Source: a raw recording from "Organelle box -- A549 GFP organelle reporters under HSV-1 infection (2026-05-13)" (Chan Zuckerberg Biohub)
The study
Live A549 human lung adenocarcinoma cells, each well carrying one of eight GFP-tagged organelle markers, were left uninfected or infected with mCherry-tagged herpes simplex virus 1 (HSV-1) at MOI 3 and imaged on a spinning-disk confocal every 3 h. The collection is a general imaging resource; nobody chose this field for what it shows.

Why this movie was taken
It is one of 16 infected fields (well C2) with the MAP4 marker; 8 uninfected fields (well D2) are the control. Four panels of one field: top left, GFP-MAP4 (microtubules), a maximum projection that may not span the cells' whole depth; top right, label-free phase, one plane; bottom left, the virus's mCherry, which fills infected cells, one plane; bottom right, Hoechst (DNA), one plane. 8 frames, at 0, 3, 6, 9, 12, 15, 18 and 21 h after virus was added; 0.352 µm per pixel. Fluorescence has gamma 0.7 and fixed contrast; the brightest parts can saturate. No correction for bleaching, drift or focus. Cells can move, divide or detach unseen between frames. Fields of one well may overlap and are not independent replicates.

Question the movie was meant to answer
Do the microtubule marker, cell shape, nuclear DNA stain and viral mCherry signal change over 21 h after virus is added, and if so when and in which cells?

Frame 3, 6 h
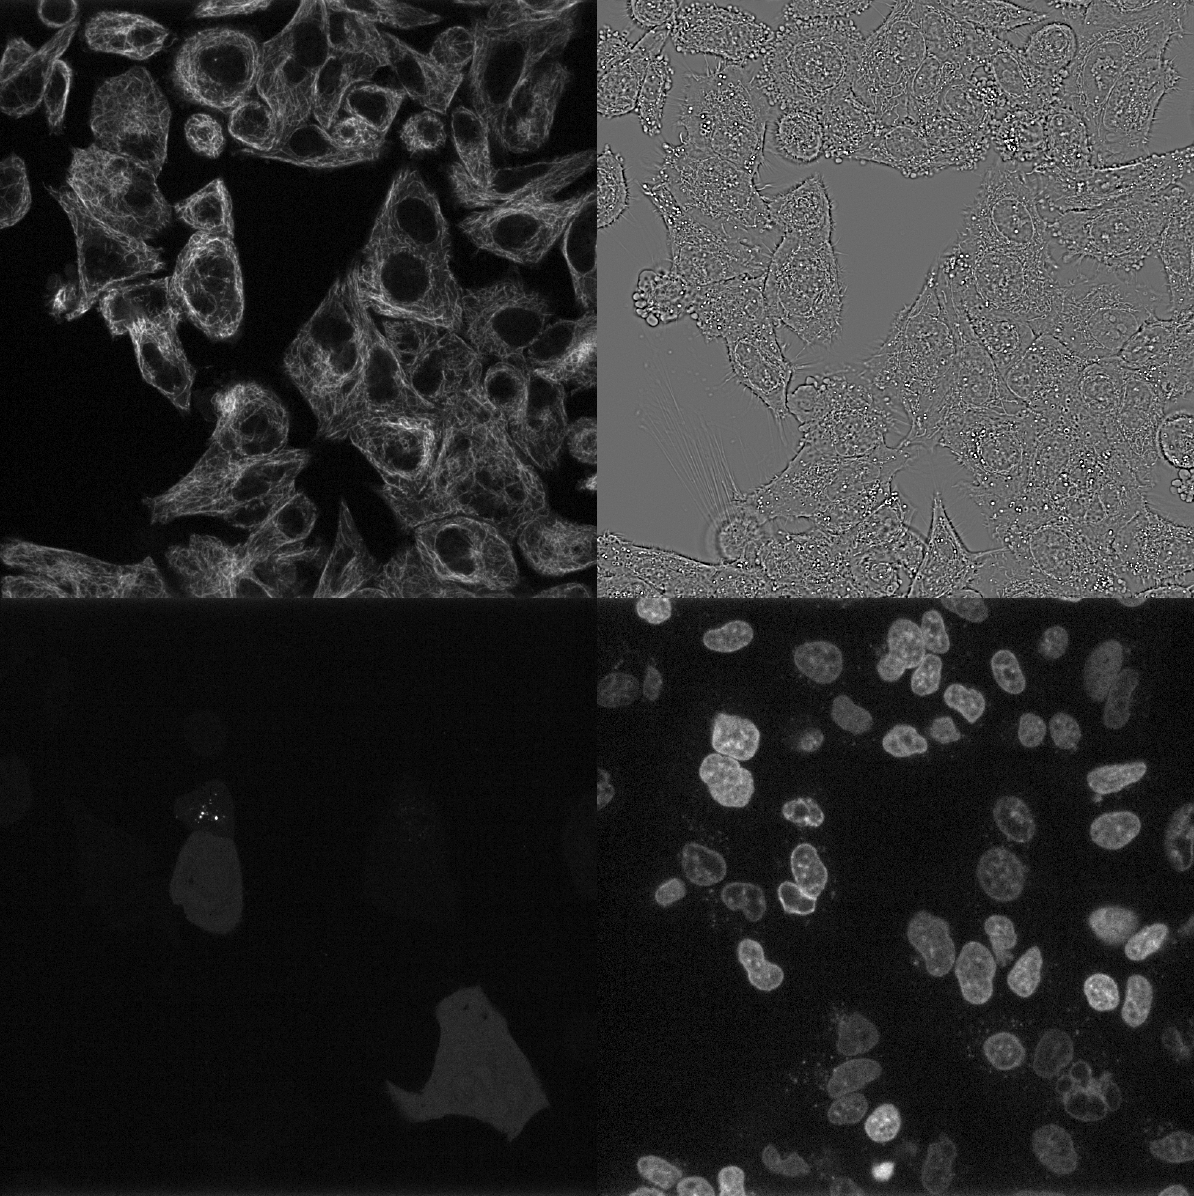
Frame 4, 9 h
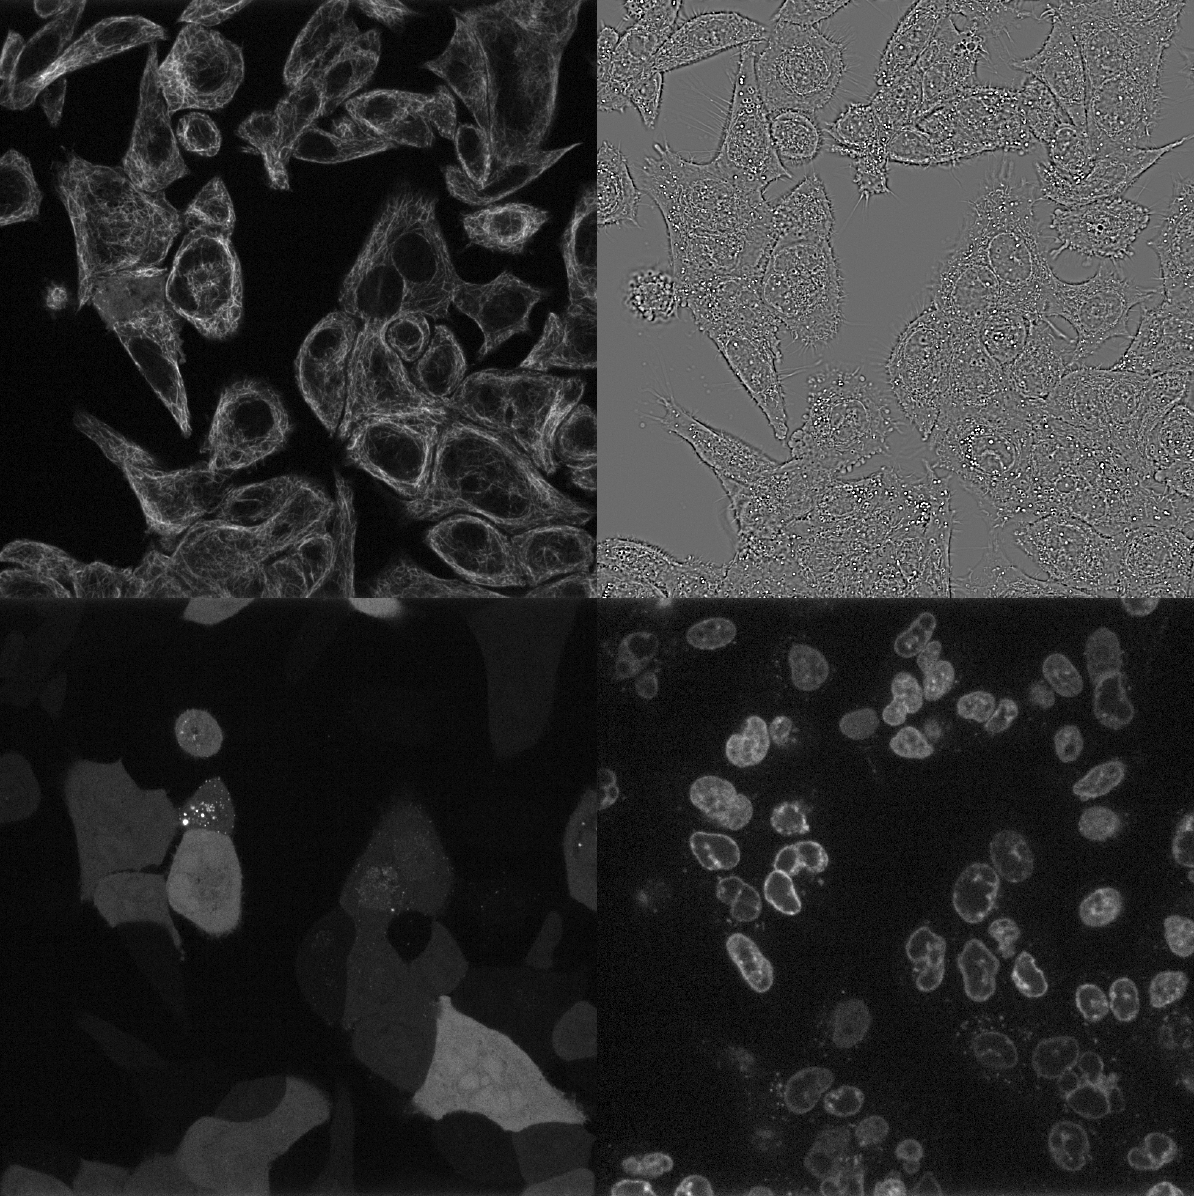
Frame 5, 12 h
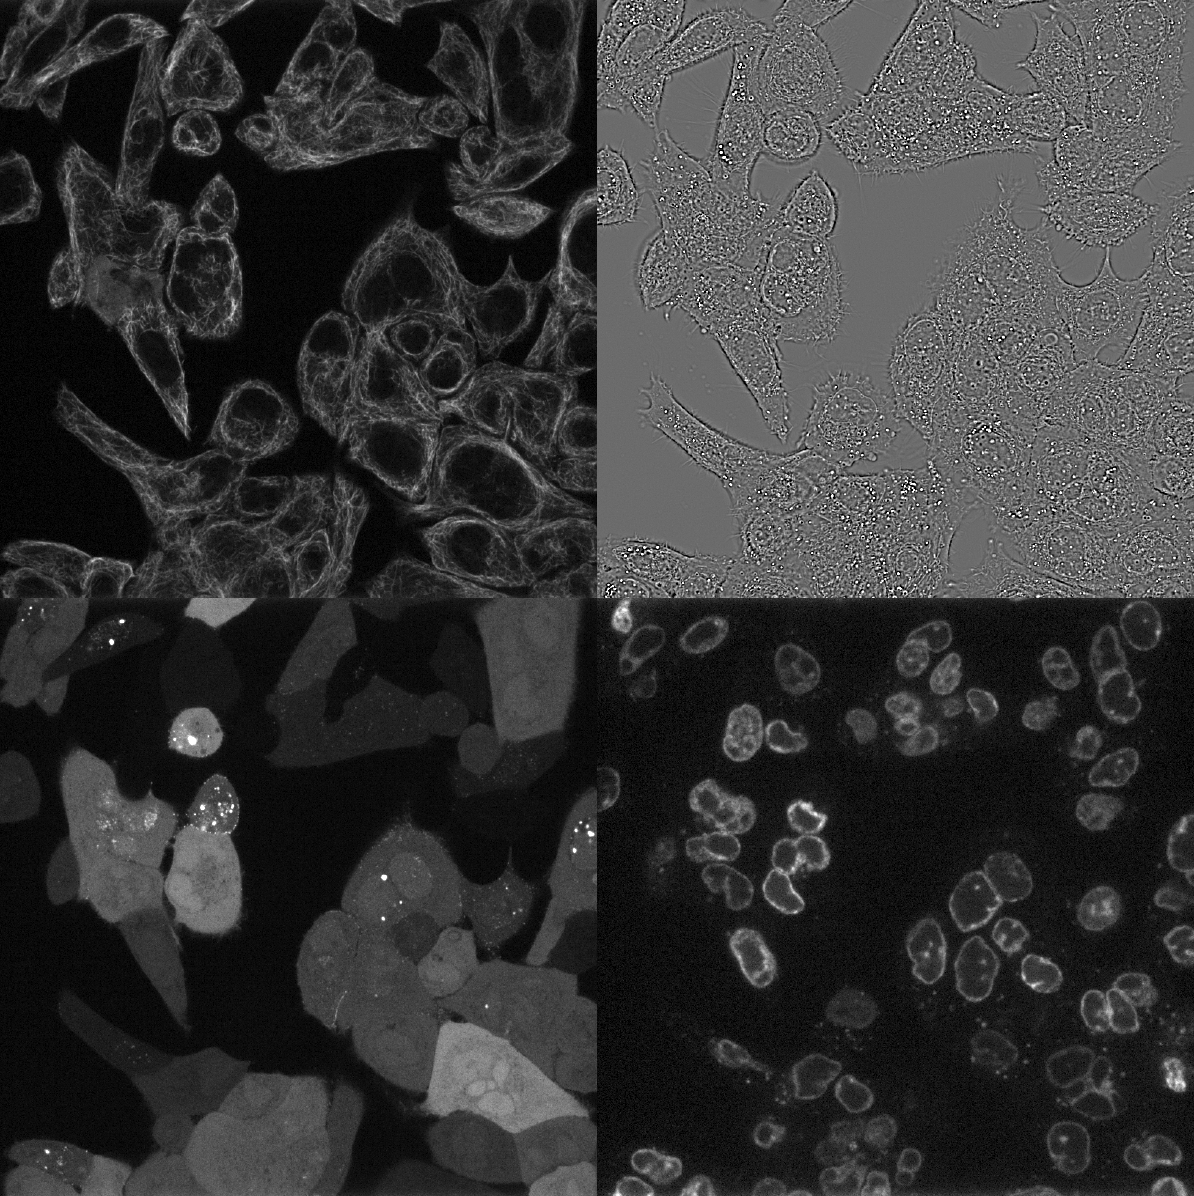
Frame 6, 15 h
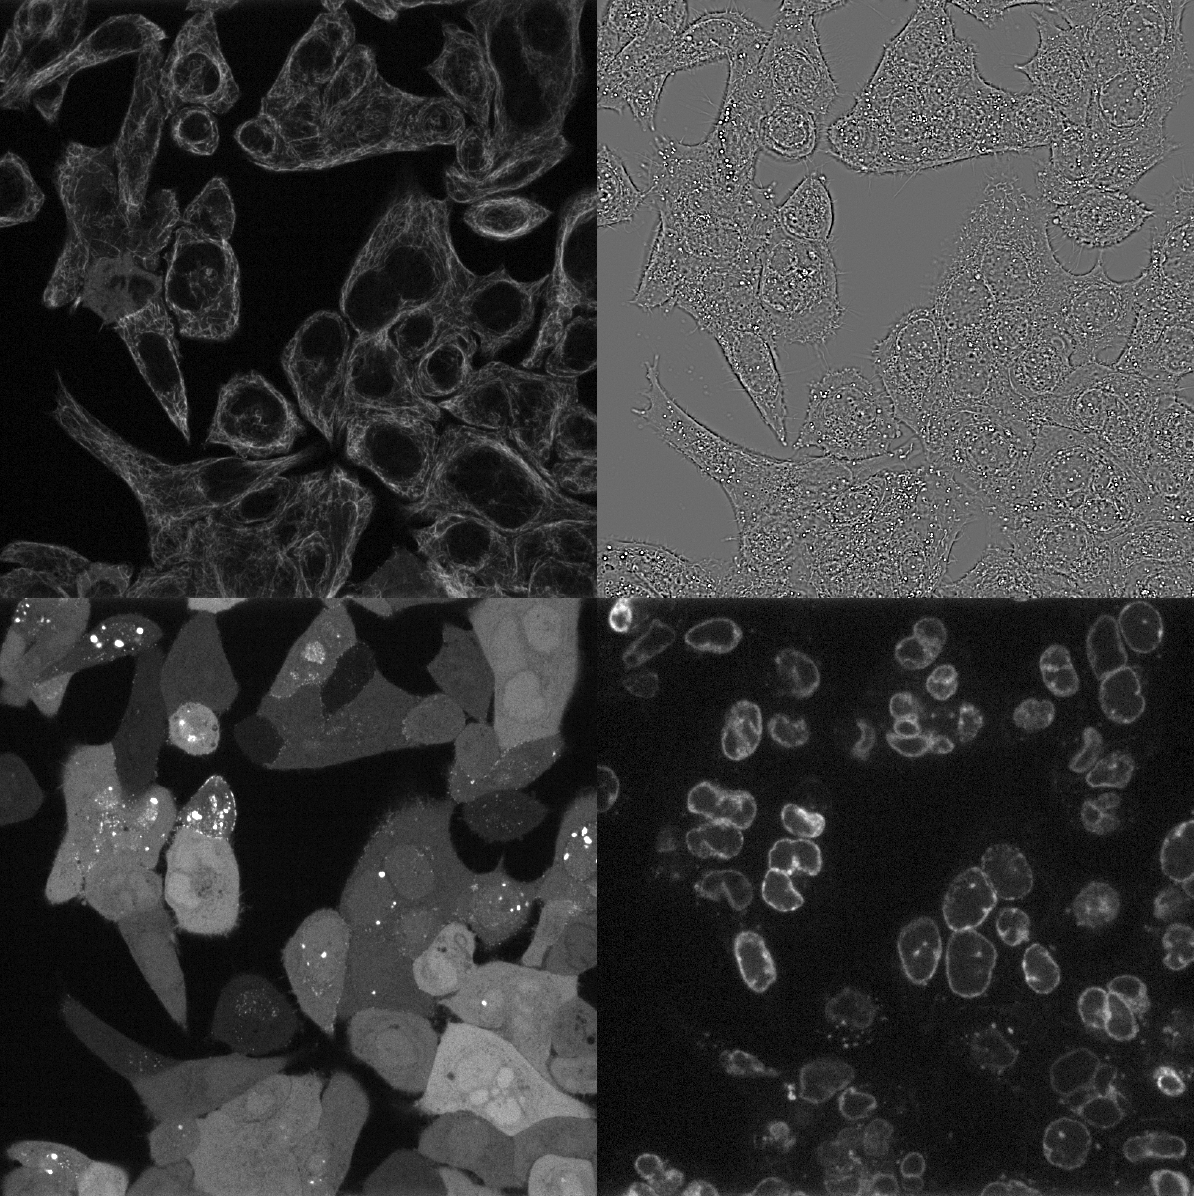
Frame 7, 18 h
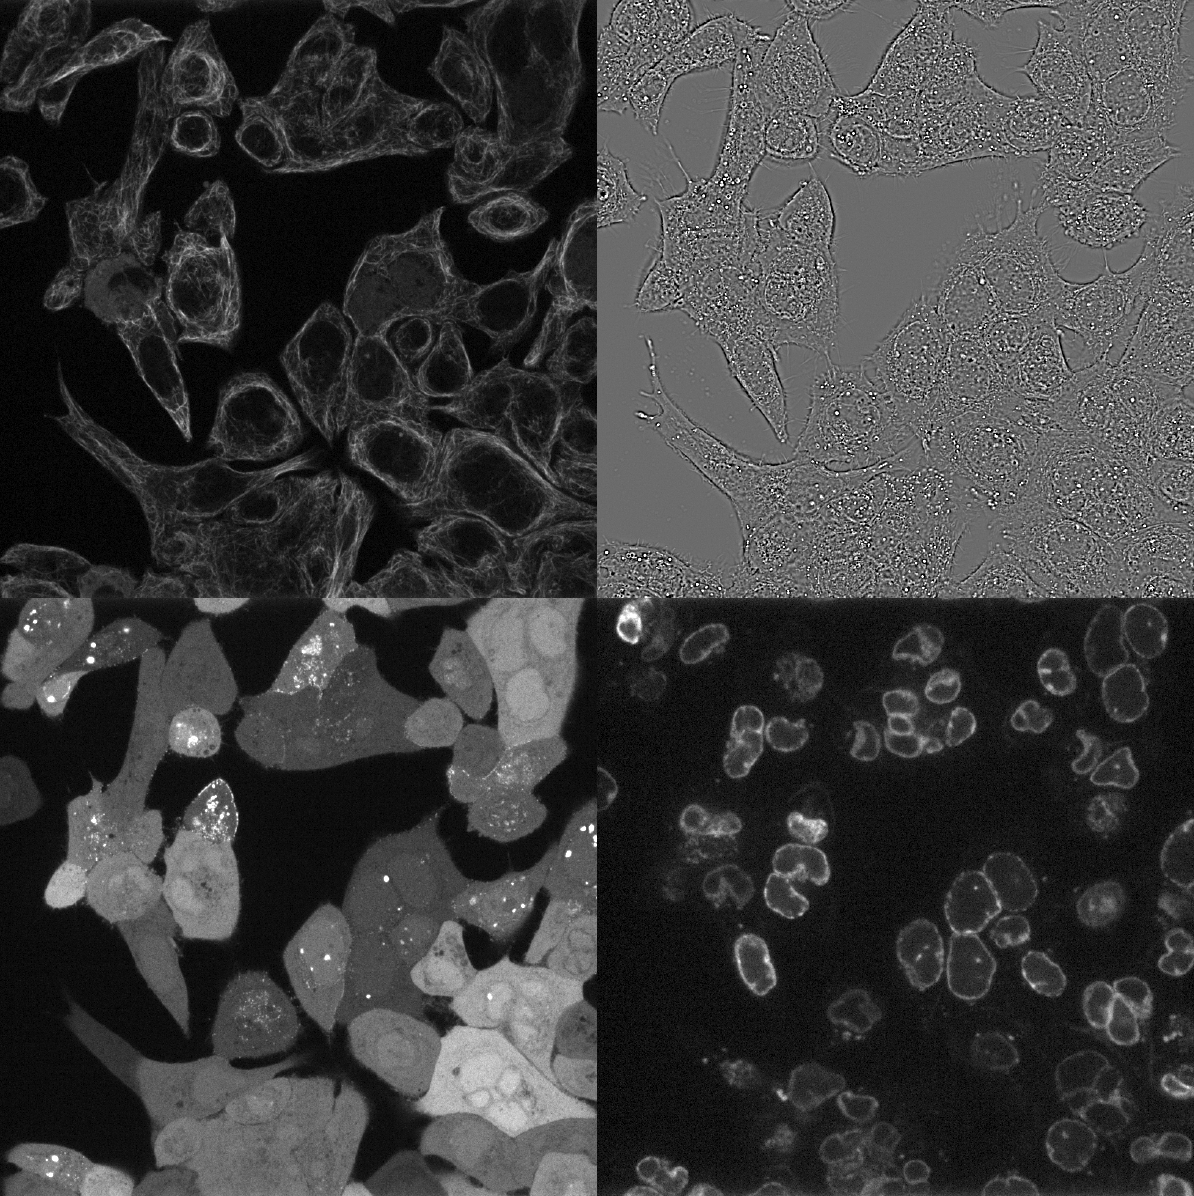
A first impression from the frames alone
Touching cells that start together keep opposite reporter states, punctate or diffuse, regardless of mCherry level. Seen: the small cell and the oval cell both turn positive by 6 h. The small cell has bright mCherry puncta from the start over a dimmer diffuse signal. The oval cell becomes brightly diffuse and stays almost free of puncta to 21 h. The late isolated cell shows nuclear puncta at 15 h while still dim, and the very bright large flat cell has few. Puncta are therefore not simply what happens above a reporter concentration. The background describes a cell-filling reporter, which does not explain them. Inference: the cells may differ in viral late-gene progress or nuclear assembly, or may carry different viral variants (for example, reporter free or fused to a structural protein).

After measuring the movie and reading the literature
Infected neighbours differ: spotted or smooth viral reporter
In cells infected with red-tagged herpes virus, 34 of 108 sampled cell regions in one well had the red signal gathered into bright spots and the rest were mostly smooth, and how bright a cell was did not reliably tell which pattern it showed; what the spots are is not known.

Two limits come first. What the mCherry is fused to, and whether the virus stock is pure, is undocumented and cannot be tested here, so no cause is shown. And the titled situation is uncommon: of 11 touching pairs with the same onset frame, 2 have opposite states at 21 h and 1 holds them from 12 h. Across all 32 touching pairs, 14 differ, as chance predicts.

The first reader's example itself is real. The small cell has 13 spots at 6 h and 23 at 21 h; the oval cell has 0-2 at all six frames, though brighter. The flat cell reaches about three times the small cell's diffuse level with no spots, and the late cell is speckled while dim. Spots copied from the small cell into the oval cell were recovered at 6 of 6 frames, so brightness does not hide such spots. Both cells are visible at 6 h, but the small cell is then just below my onset threshold, so their starts may differ by up to 3 h.

Spotted and smooth cells coexist in all four infected fields, one well: 34 of 108 hand-placed regions had over 1% of signal in spots, and two uninfected fields had none. Pooled, spots do not follow brightness, but in one field they fall with it (rho -0.60). Later-onset cells are somewhat more spotted. States persist above chance, yet 16 of 87 regions change.

Could imaging make this? mCherry is one plane, not a projection, so spots above or below are missed. The oval cell's nuclei are in plane, which makes this unlikely for that pair but leaves it open for changing cells. Gamma was reversed; saturation only underestimates the brightest spots.

Biologically, most spot signal lies over nuclei, and in the small cell it moves to the cytoplasm with a late bright edge; the other punctate cells do not generally show this. Smooth cells have marginated DNA at least as strongly, against an early stall. A tagged capsid or tegument protein, or its aggregate, is the likeliest inference.

The nearest paper opened, PMC3432071, already shows nuclear VP26 spots and tag-driven aggregates differing between cells, in most nuclei by 8-10 h. The lower share here leaves a mixed stock open. Class changes, and foci appearing at different times in the nuclei of one multinucleate cell, lean slightly towards differences in assembly or aggregation. What remains new is live persistence and a weak link to reporter level, in one well. Knowing the fused gene would probably settle it.

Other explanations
1. Single focal plane: about 10% for the named pair (oval nuclei are in plane and it is near spot-free in 6 of 6 frames); it may cause part of the 16 of 87 changes. No mCherry z-stack, so not excluded. 2. Reporter level alone: not supported in the pooled 108, but one of four fields has fewer spots at higher level. 3. Time since onset alone: weak and reversed, later-onset more punctate. It cannot explain the named pair by itself, though their onsets may differ by up to 3 h. 4. Brightness hiding spots: excluded for spots like the small cell's (spike-in), not for faint specks. 5. Lysosomal mCherry: about 10%; most spot signal is over nuclei. 6. Autofluorescence or bleed-through: under 3%; none in 16 control frames, no matching GFP or DNA spots seen. 7. Early stalled infection in diffuse cells: about 10%; DNA is marginated, but late-gene expression was not measured. 8. Free mCherry partitioning into nuclear bodies, no fusion: about 15%, not excluded.

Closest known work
Nearest: PMC3432071 (opened). Same: fluorescent VP26 HSV-1 makes nuclear spots and tag-dependent aggregates, cytoplasmic particles, marginated chromatin, and cells are scored none/single/grainy/aggregate. Different: known tag, fixed time points, mostly Vero cells, most nuclei positive by 8-10 h, no bright diffuse class in the passages read. Left as new: following the same live cells for 9-15 h and the weak link with reporter level, with an unknown tag. PMC5977239 (opened in passages): some VP26 fusions aggregate and some stocks revert to non-fluorescent mutants; not a diffuse variant. PMC12153267 (opened in passages): nucleocapsid maturation only above a late-protein threshold; here spots do not follow level, but this reporter's class is unknown. PMC6570482 (opened in passages): single cells differ in ICP4 pattern (diffuse, foci); different protein. PMC5138200 (opened in passages): few genomes start expression per cell; NLS-mCherry and UL25-mCherry viruses exist; no puncta study. PMC12716837 and PMC9431706: abstracts only.

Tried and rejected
Watershed segmentation split cells and nuclei wrongly; hand-placed ROIs used instead. The relative spot threshold could favour dim cells; a noise-scaled detector gives nearly the same number punctate. Persistence survives spot thresholds of 0.2-4%. My earlier claim of nucleus-autonomous foci in the C_2_5 multinucleate cell was narrowed: one nucleus leads (5-8 foci at 9-21 h), but a second reaches 3-4, and by 21 h the remaining two show 1 and 2. It is one cell, and I did not test that it is a true shared cytoplasm rather than overlapping cells. Nuclear-to-cytoplasmic movement as a general rule: rejected, median nuclear share stays about 0.9. Opposite states in touching cells as a special neighbour effect: rejected, 14 of 32 pairs differ, as chance predicts.

